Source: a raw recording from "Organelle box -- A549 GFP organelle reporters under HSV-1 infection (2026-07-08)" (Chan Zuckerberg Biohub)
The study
Live A549 human lung adenocarcinoma cells, each well carrying one GFP-tagged organelle marker, were left uninfected or given mCherry-tagged herpes simplex virus 1 (HSV-1) at MOI 3 and imaged on a spinning-disk confocal. With this marker there are 32 infected fields (wells B1, C1) and 18 uninfected fields (A1, D1).

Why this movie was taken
It is one infected field of a collection pairing organelle reporters with label-free, viral and nuclear channels; it was not chosen for what it shows and may be uneventful. Top left: GFP-SEC61B, endoplasmic reticulum marker (maximum projection, which may miss part of the cell depth). Top right: label-free phase, one plane. Bottom left: viral mCherry, which fills infected cells, one plane. Bottom right: Hoechst (DNA), one plane. Seven frames, at 0, 3, 6, 9, 12, 15 and 18 h after virus was added; 0.351 µm per pixel. Cells can move, divide or detach unseen between frames. Fluorescence is reduced in size, shown at gamma 0.7 with fixed contrast, and can saturate. No correction for bleaching, drift or focus. Fields of one well may overlap and are not independent replicates.

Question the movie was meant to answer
Do the ER marker, cell shape, viral mCherry signal and nuclei change over 18 h after virus addition, and if so when and in which cells?

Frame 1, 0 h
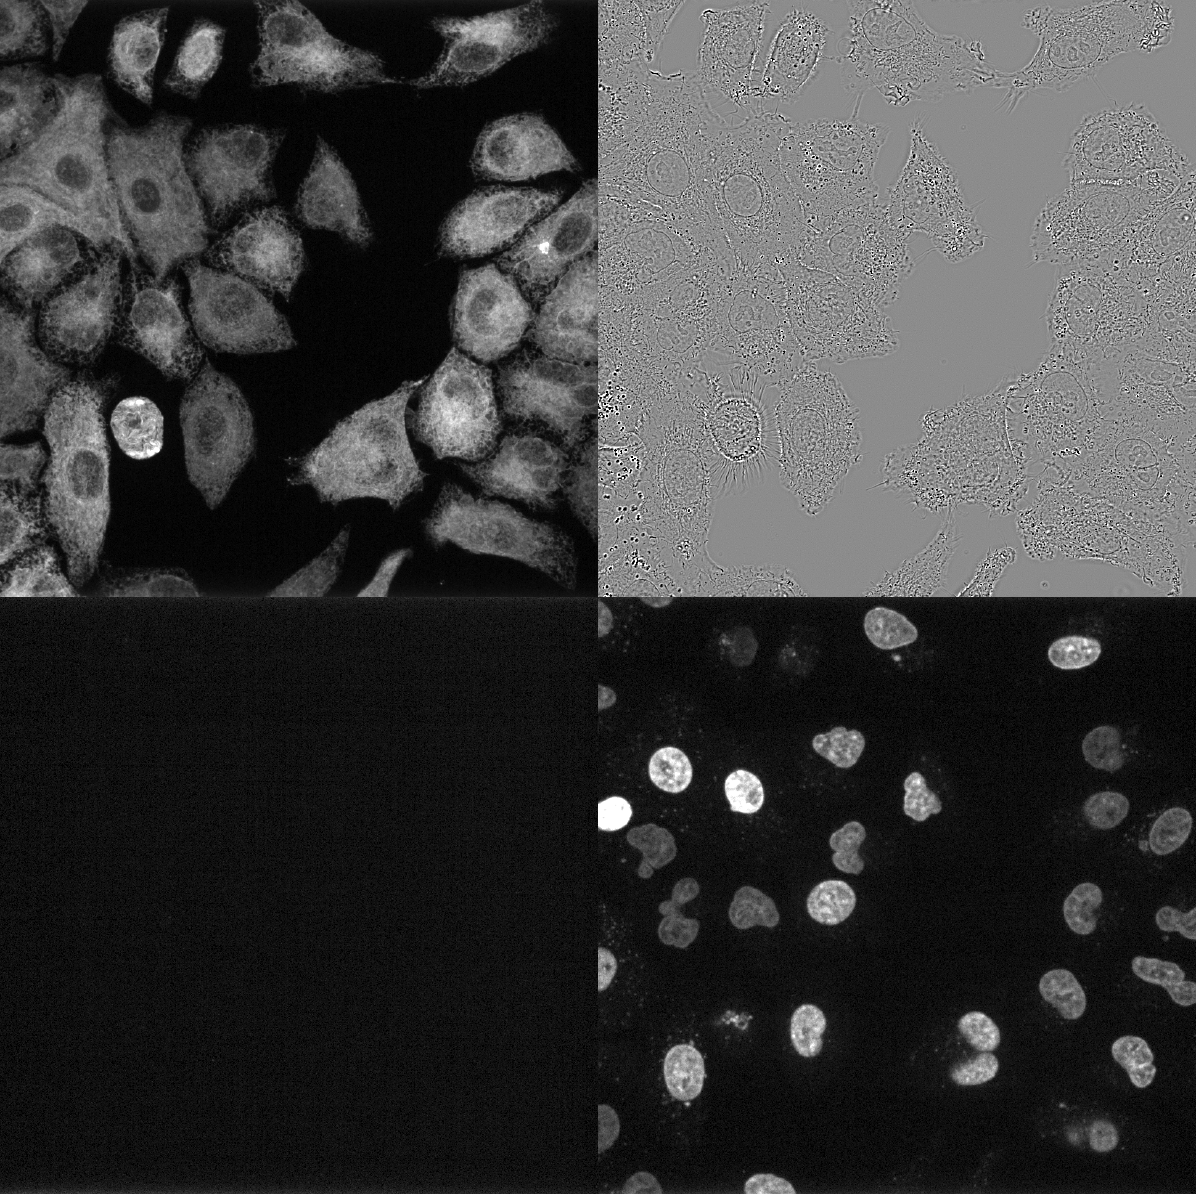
These A549 cells are about to meet a virus that needs both their nucleus and their endoplasmic reticulum (ER). SEC61B is a subunit of the translocon, the channel that threads new secretory and membrane proteins into the ER, so its GFP tag outlines that membrane, including the nuclear envelope. HSV-1 is known to deliver its DNA into the nucleus, build replication compartments that push host chromatin aside, make its glycoproteins on the ER, and send capsids out through the nuclear envelope. At MOI 3, about 95% of cells should in theory receive at least one infectious unit, though not in synchrony.

At 0 h the cells look uninfected: no viral mCherry rises above background, as expected before viral genes have been expressed. The cells are spread and adherent, in patches around open substrate, and their ER reaches from the nuclear rim into a lacy periphery. Hoechst shows textured interphase chromatin; several nuclei are lobed or paired, so irregular nuclear shape predates infection here. One rounded cell, tethered by retraction fibres, has bright, compacted ER and a small cluster of clumped DNA with no smooth nuclear outline. It is probably in mitosis, though a dying cell is possible. Rounding alone therefore cannot be read as viral damage later.

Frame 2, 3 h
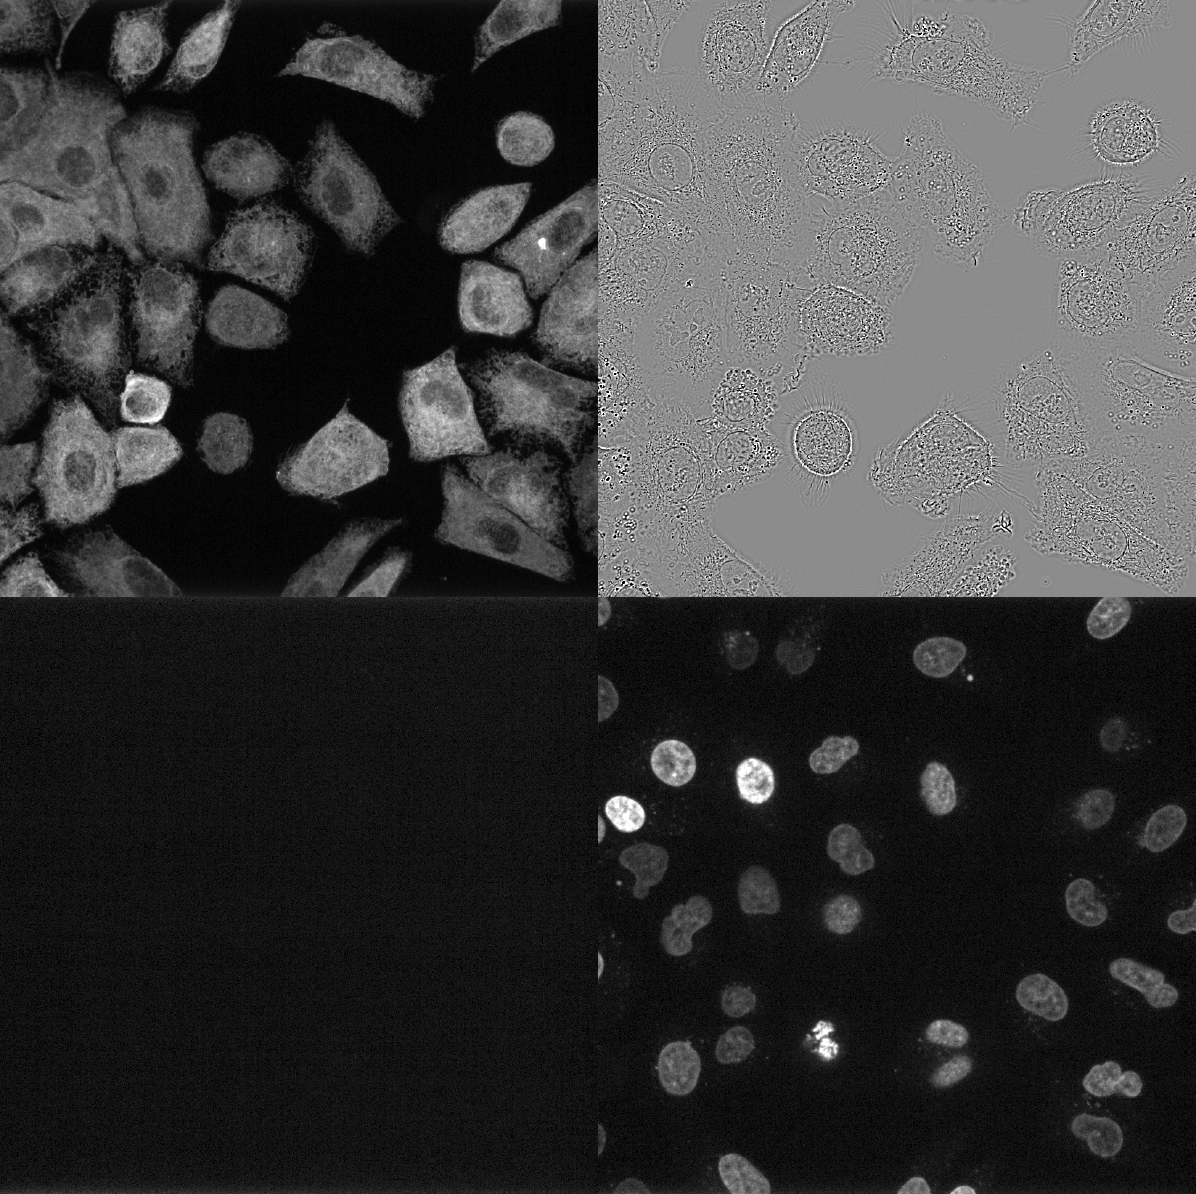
Mitosis continues in this field while the virus, if it has entered, remains unreported. The rounded cell from 0 h now has two small neighbouring cells in its place, each with its own smooth nucleus and compact, SEC61B-rich ER. That makes division much the likelier reading, with nuclear envelopes rebuilt. Next to them, a previously spread cell has rounded on retraction fibres, and its DNA is now bright and clumped, so it is probably in mitosis too, though death is not excluded.

Another cell, at the patch edge across the gap, has rounded yet keeps a small, smooth, uncondensed nucleus. Several others have drawn in, their ER losing its lacy fringe for a smoother, denser margin. Early virus-driven loss of adhesion is possible, but so are motility, handling stress or approaching mitosis, and at least one cell has spread instead. Viral mCherry is still at background, which fits the lag before reporter protein accumulates and matures and does not show that cells escaped infection.

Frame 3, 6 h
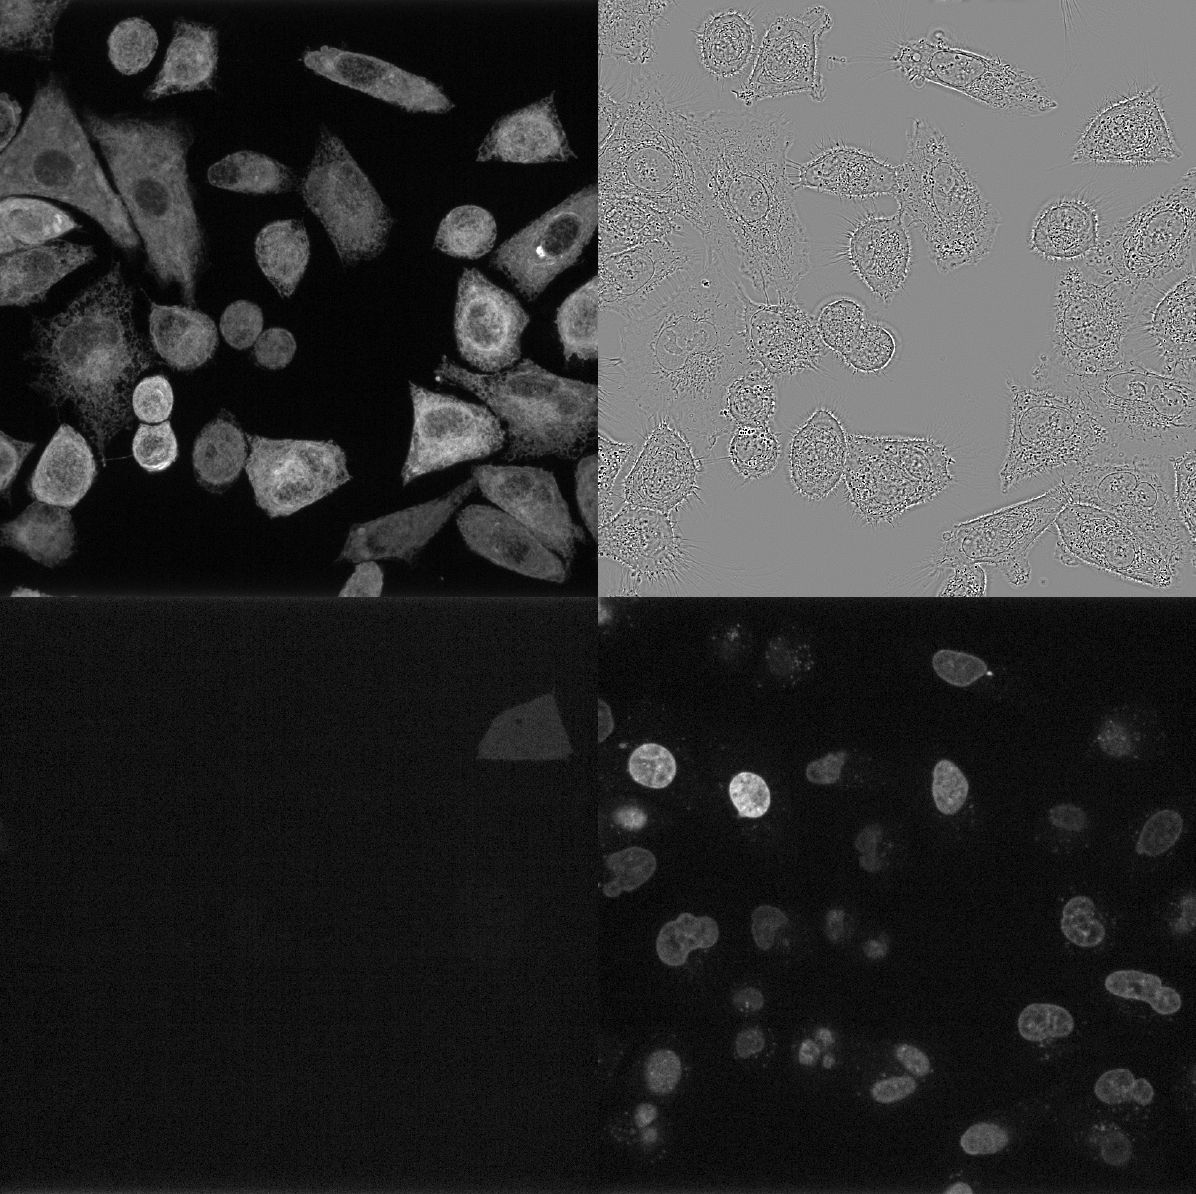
The virus has now reached detectable gene expression in one cell: the cell that was rounded across the gap at 3 h has apparently re-spread into an angular shape, and mCherry fills it faintly. Its earlier rounding was therefore reversible and not a sign of terminal damage. The other cells remain at background, apart from traces at the field's left edge and in one cell of the patch across the gap, consistent with asynchronous entry and reporter maturation.

Many mCherry-negative cells have retracted, opening gaps and packing their ER into compact bodies, while a few neighbours keep a lacy, spread network. Cells covered about 52% of the field at 0 h and 39% now, whereas in two uninfected fields cell cover rose over the same 6 h. That favours infection acting ahead of the reporter over shared handling stress. HSV-1-infected cells are known to round up, more slowly when the viral pUL7-pUL51 complex stabilises focal adhesions (PMC5215335); nothing here reports adhesion directly.

Division also continues: two small cells with matching dim SEC61B probably replace one cell. The clumped-DNA cell has flattened, undivided, with several small nuclei, suggesting mitotic exit without cytokinesis. Hoechst dimming is partly shared with uninfected nuclei, and in rounded cells may also reflect nuclei leaving the focal plane.

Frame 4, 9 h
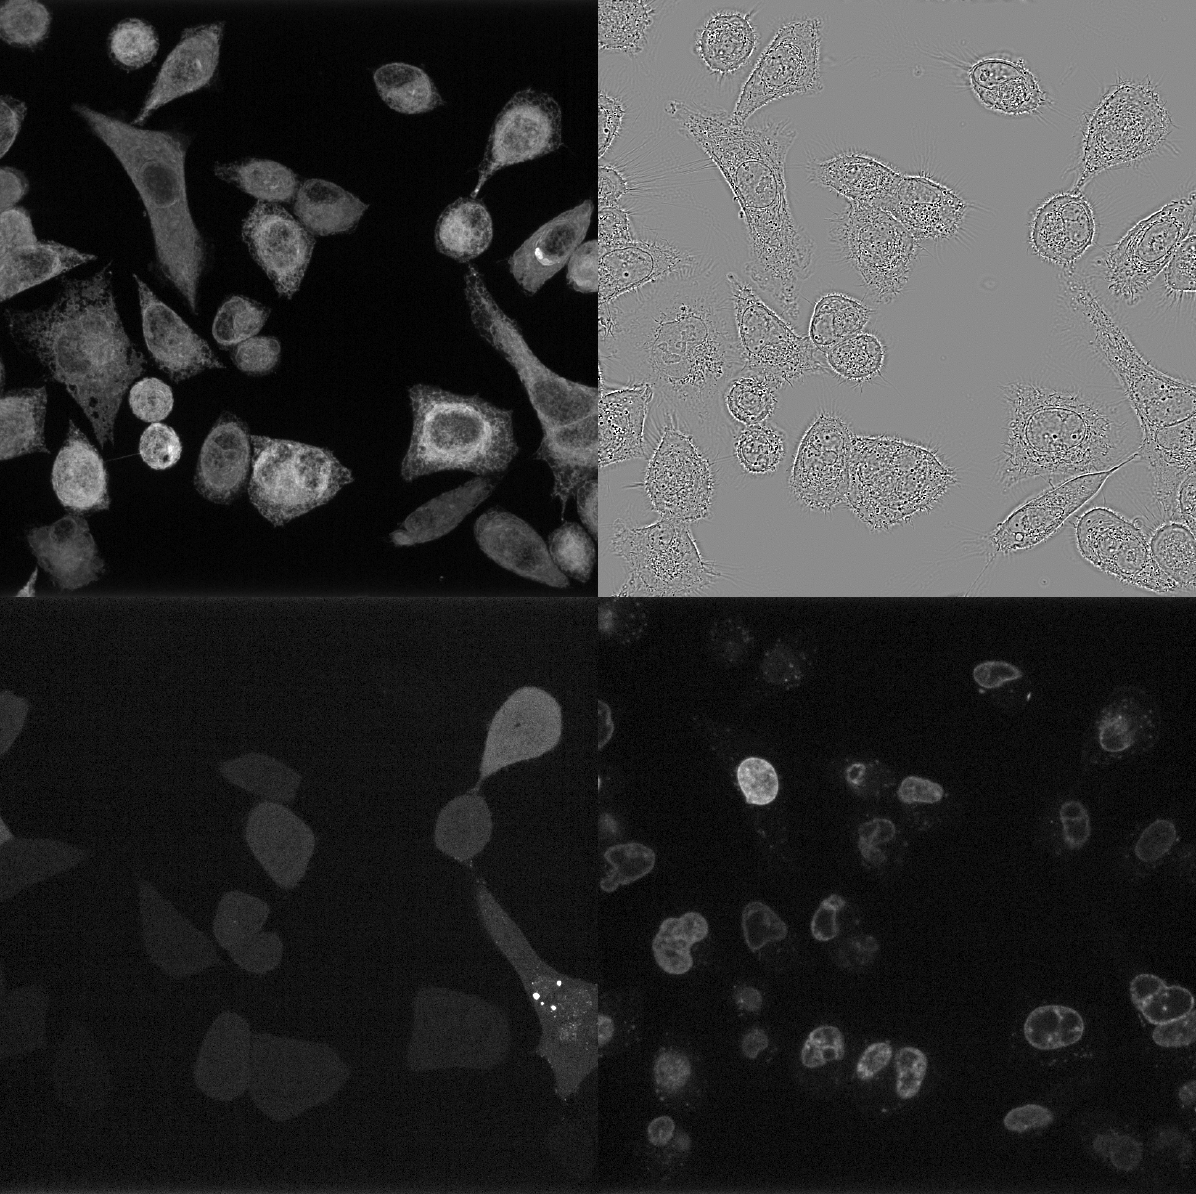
Viral gene expression has spread from one cell to roughly half the field. The first mCherry-positive cell is now the brightest and has drawn into a teardrop, while most others are faint, as expected if entry or expression began at different times. The small pair probably born by division are both positive, so either the parent was already infected or each daughter was.

Host chromatin is being pushed to the nuclear rim around Hoechst-poor interiors, clearest in the square positive cell, consistent with viral replication compartments; nuclei in two uninfected fields keep even, textured chromatin at this time. A retracted cell whose mCherry is barely, if at all, above background shows a similar rim, so nuclear change may precede clear reporter signal. The spread cell with bright, textured chromatin remains negative; its similar neighbour has left or detached.

Retraction is not universal: the square cell has stayed spread throughout (about 800-1,000 µm²), yet its ER has drawn inward. SEC61B beside the nucleus is now nearly three times as strong as in the periphery, against about twice at 6 h, while the nucleus has grown from roughly 260 to 300 µm². Several positive cells keep lacy ER fringes. The earlier "several small nuclei" now look tightly apposed or lobed within one undivided cell, so mitotic exit without cytokinesis remains possible.

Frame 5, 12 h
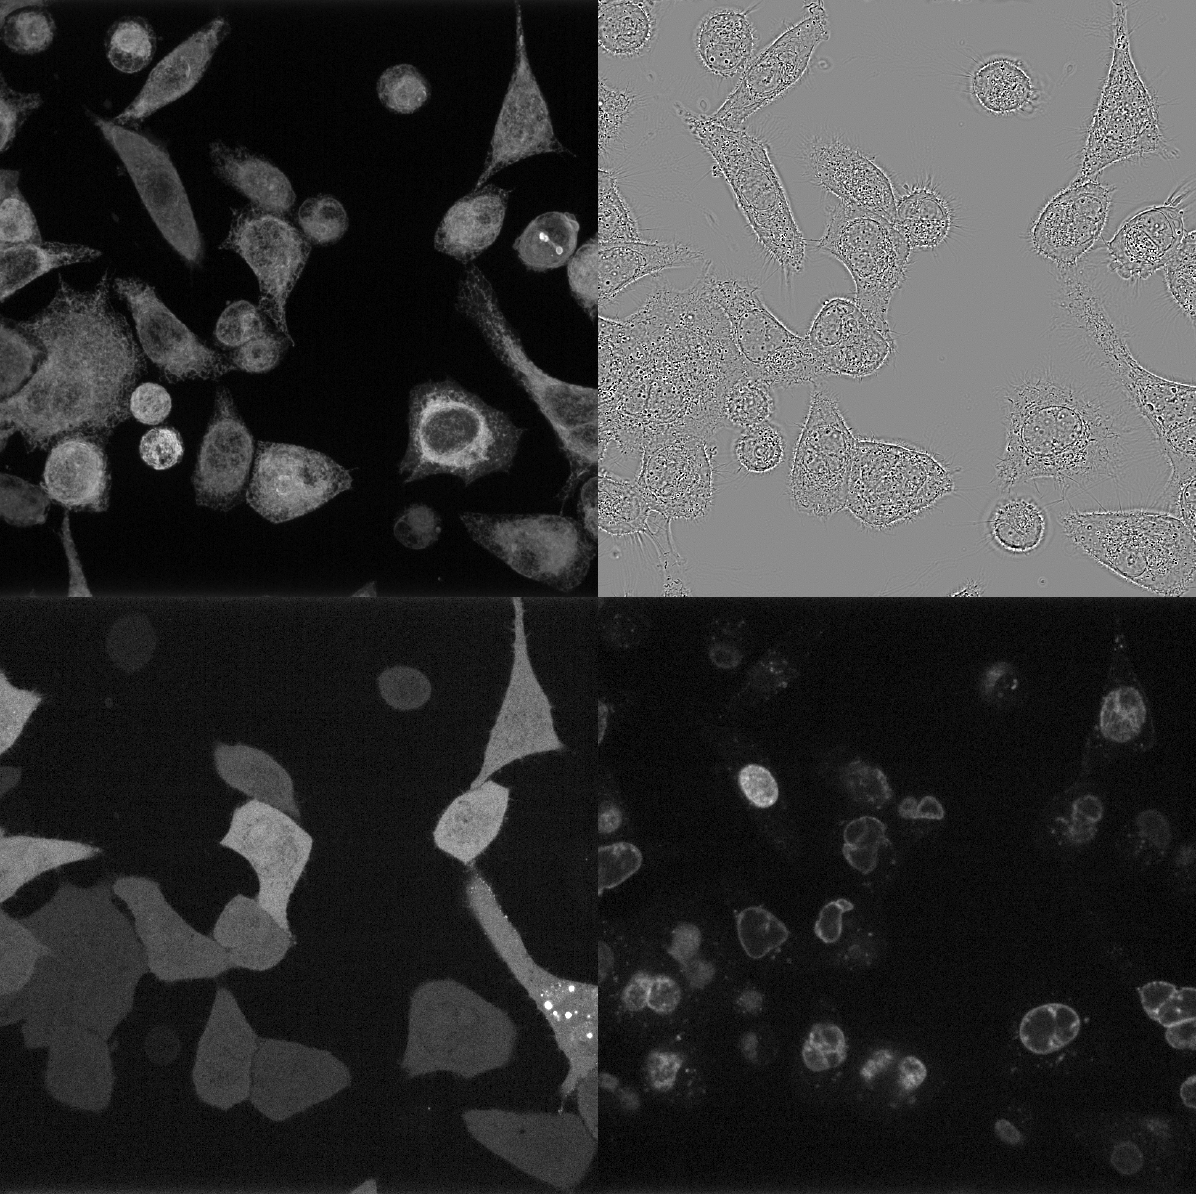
Infected cells have probably begun to fuse as viral gene expression reaches most of the field. At 9 h the large lacy cell on the left was mCherry-negative beside a faintly positive neighbour; now one outline holds both sets of nuclei, with mCherry and SEC61B running through them without a boundary. Even reporter across the whole body fits mixed cytoplasm better than two overlapping cells, though the joining itself fell between frames. HSV-1 glycoproteins on the cell surface are known to drive cell-to-cell fusion (PMC8472851). The small positive pair also shares one outline but keeps two ER bodies, so overlap or fusion is possible there.

Reporter levels stay uneven. The first mCherry-positive cell has re-spread into a triangle with a long process, and its neighbour below and the central cell have overtaken it. Reporter onset therefore does not predict later output; genome dose and host state probably contribute.

The retracted cell with a chromatin rim and scarcely any mCherry at 9 h is now clearly positive and round. The central cluster's right-hand cell, still negative, has rounded and its nucleus has become lobed and rimmed, a cleaner case of nuclear change without reporter. The spindle-shaped negative cell keeps bright, textured chromatin.

In the square cell the nucleus has grown to about 360 µm², chromatin strands still divide Hoechst-poor compartments, and the perinuclear SEC61B ring holds its 9 h contrast with the periphery.

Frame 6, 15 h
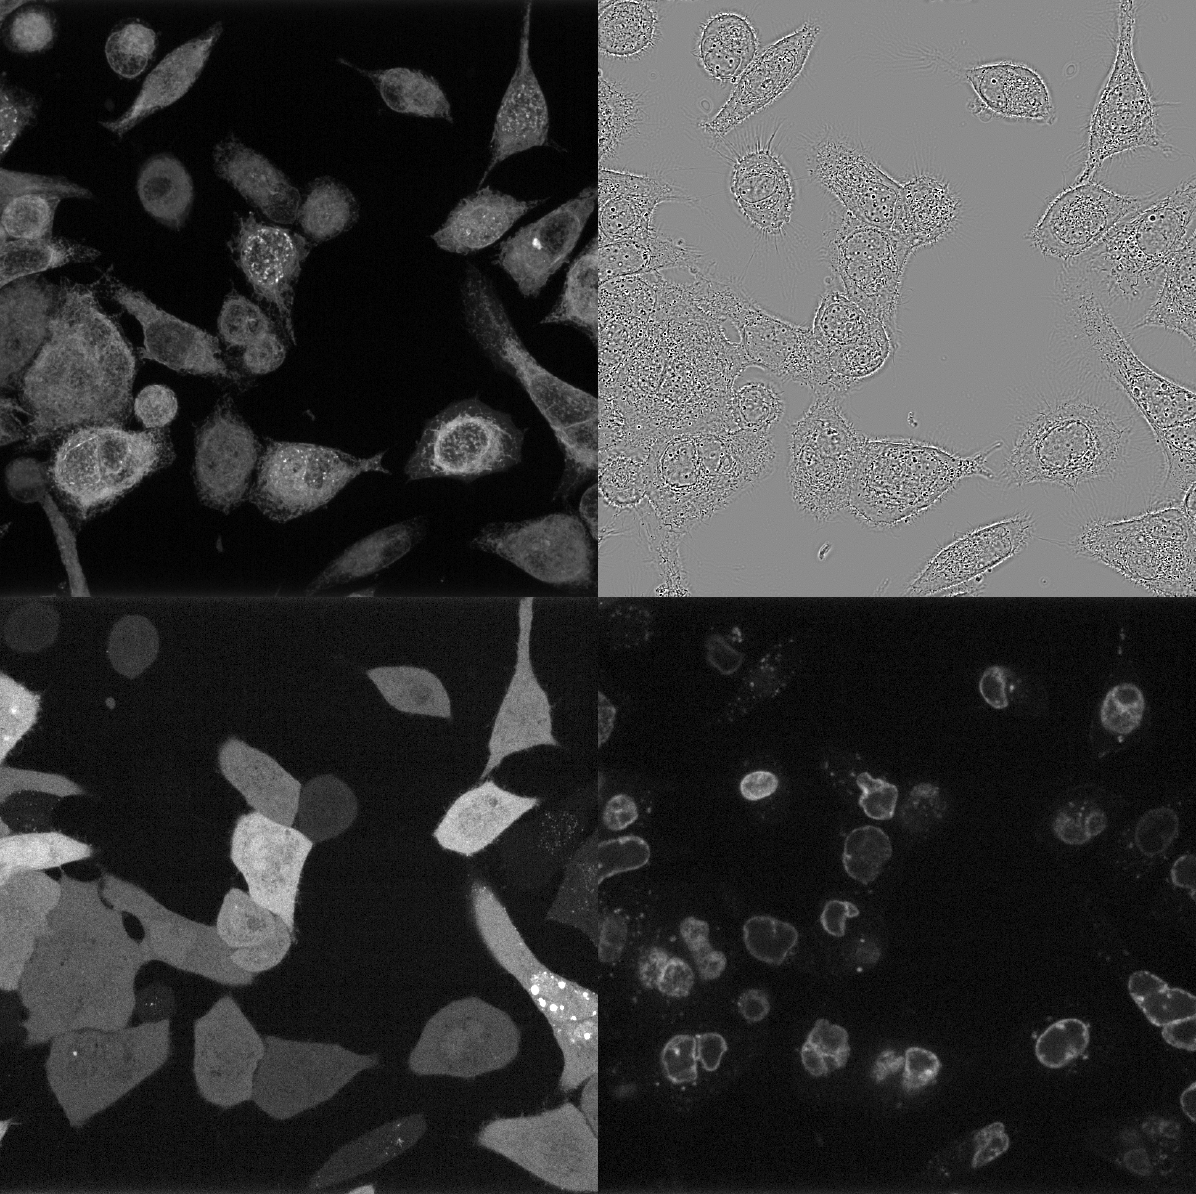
The infected cells are entering a stage of ER and nuclear-envelope remodelling. In the central cell, the square cell, the first mCherry-positive cell, the lower-left cell and the right-hand cell of the lower pair, SEC61B now gathers into bright puncta and short strands, mostly over and around the nucleus. In the central cell the surrounding ER has dimmed as the puncta appeared. Nuclear membranes are known to expand during HSV-1 infection, with abundant folds when the viral kinase Us3 is missing (PMC6584977), but stressed or overloaded ER could look similar. The lower pair's left cell is brighter in mCherry than its right partner yet shows few puncta, so reporter level does not predict this change.

The square cell has lost most of its dividing chromatin strands, leaving a rim, as if replication compartments have merged. The central cluster's right-hand cell is now positive, after its nucleus changed. The spindle-shaped negative cell has rounded with bright chromatin and no mCherry.

The upper round positive cell has re-spread. The lower-left cell has widened around two abutting nuclei, while the lower of the two small daughter cells beside it is gone; with a joined cell already present next door, fusion is the likelier reading, though detachment and nuclear lobing remain possible. The remaining daughter has turned faintly positive.

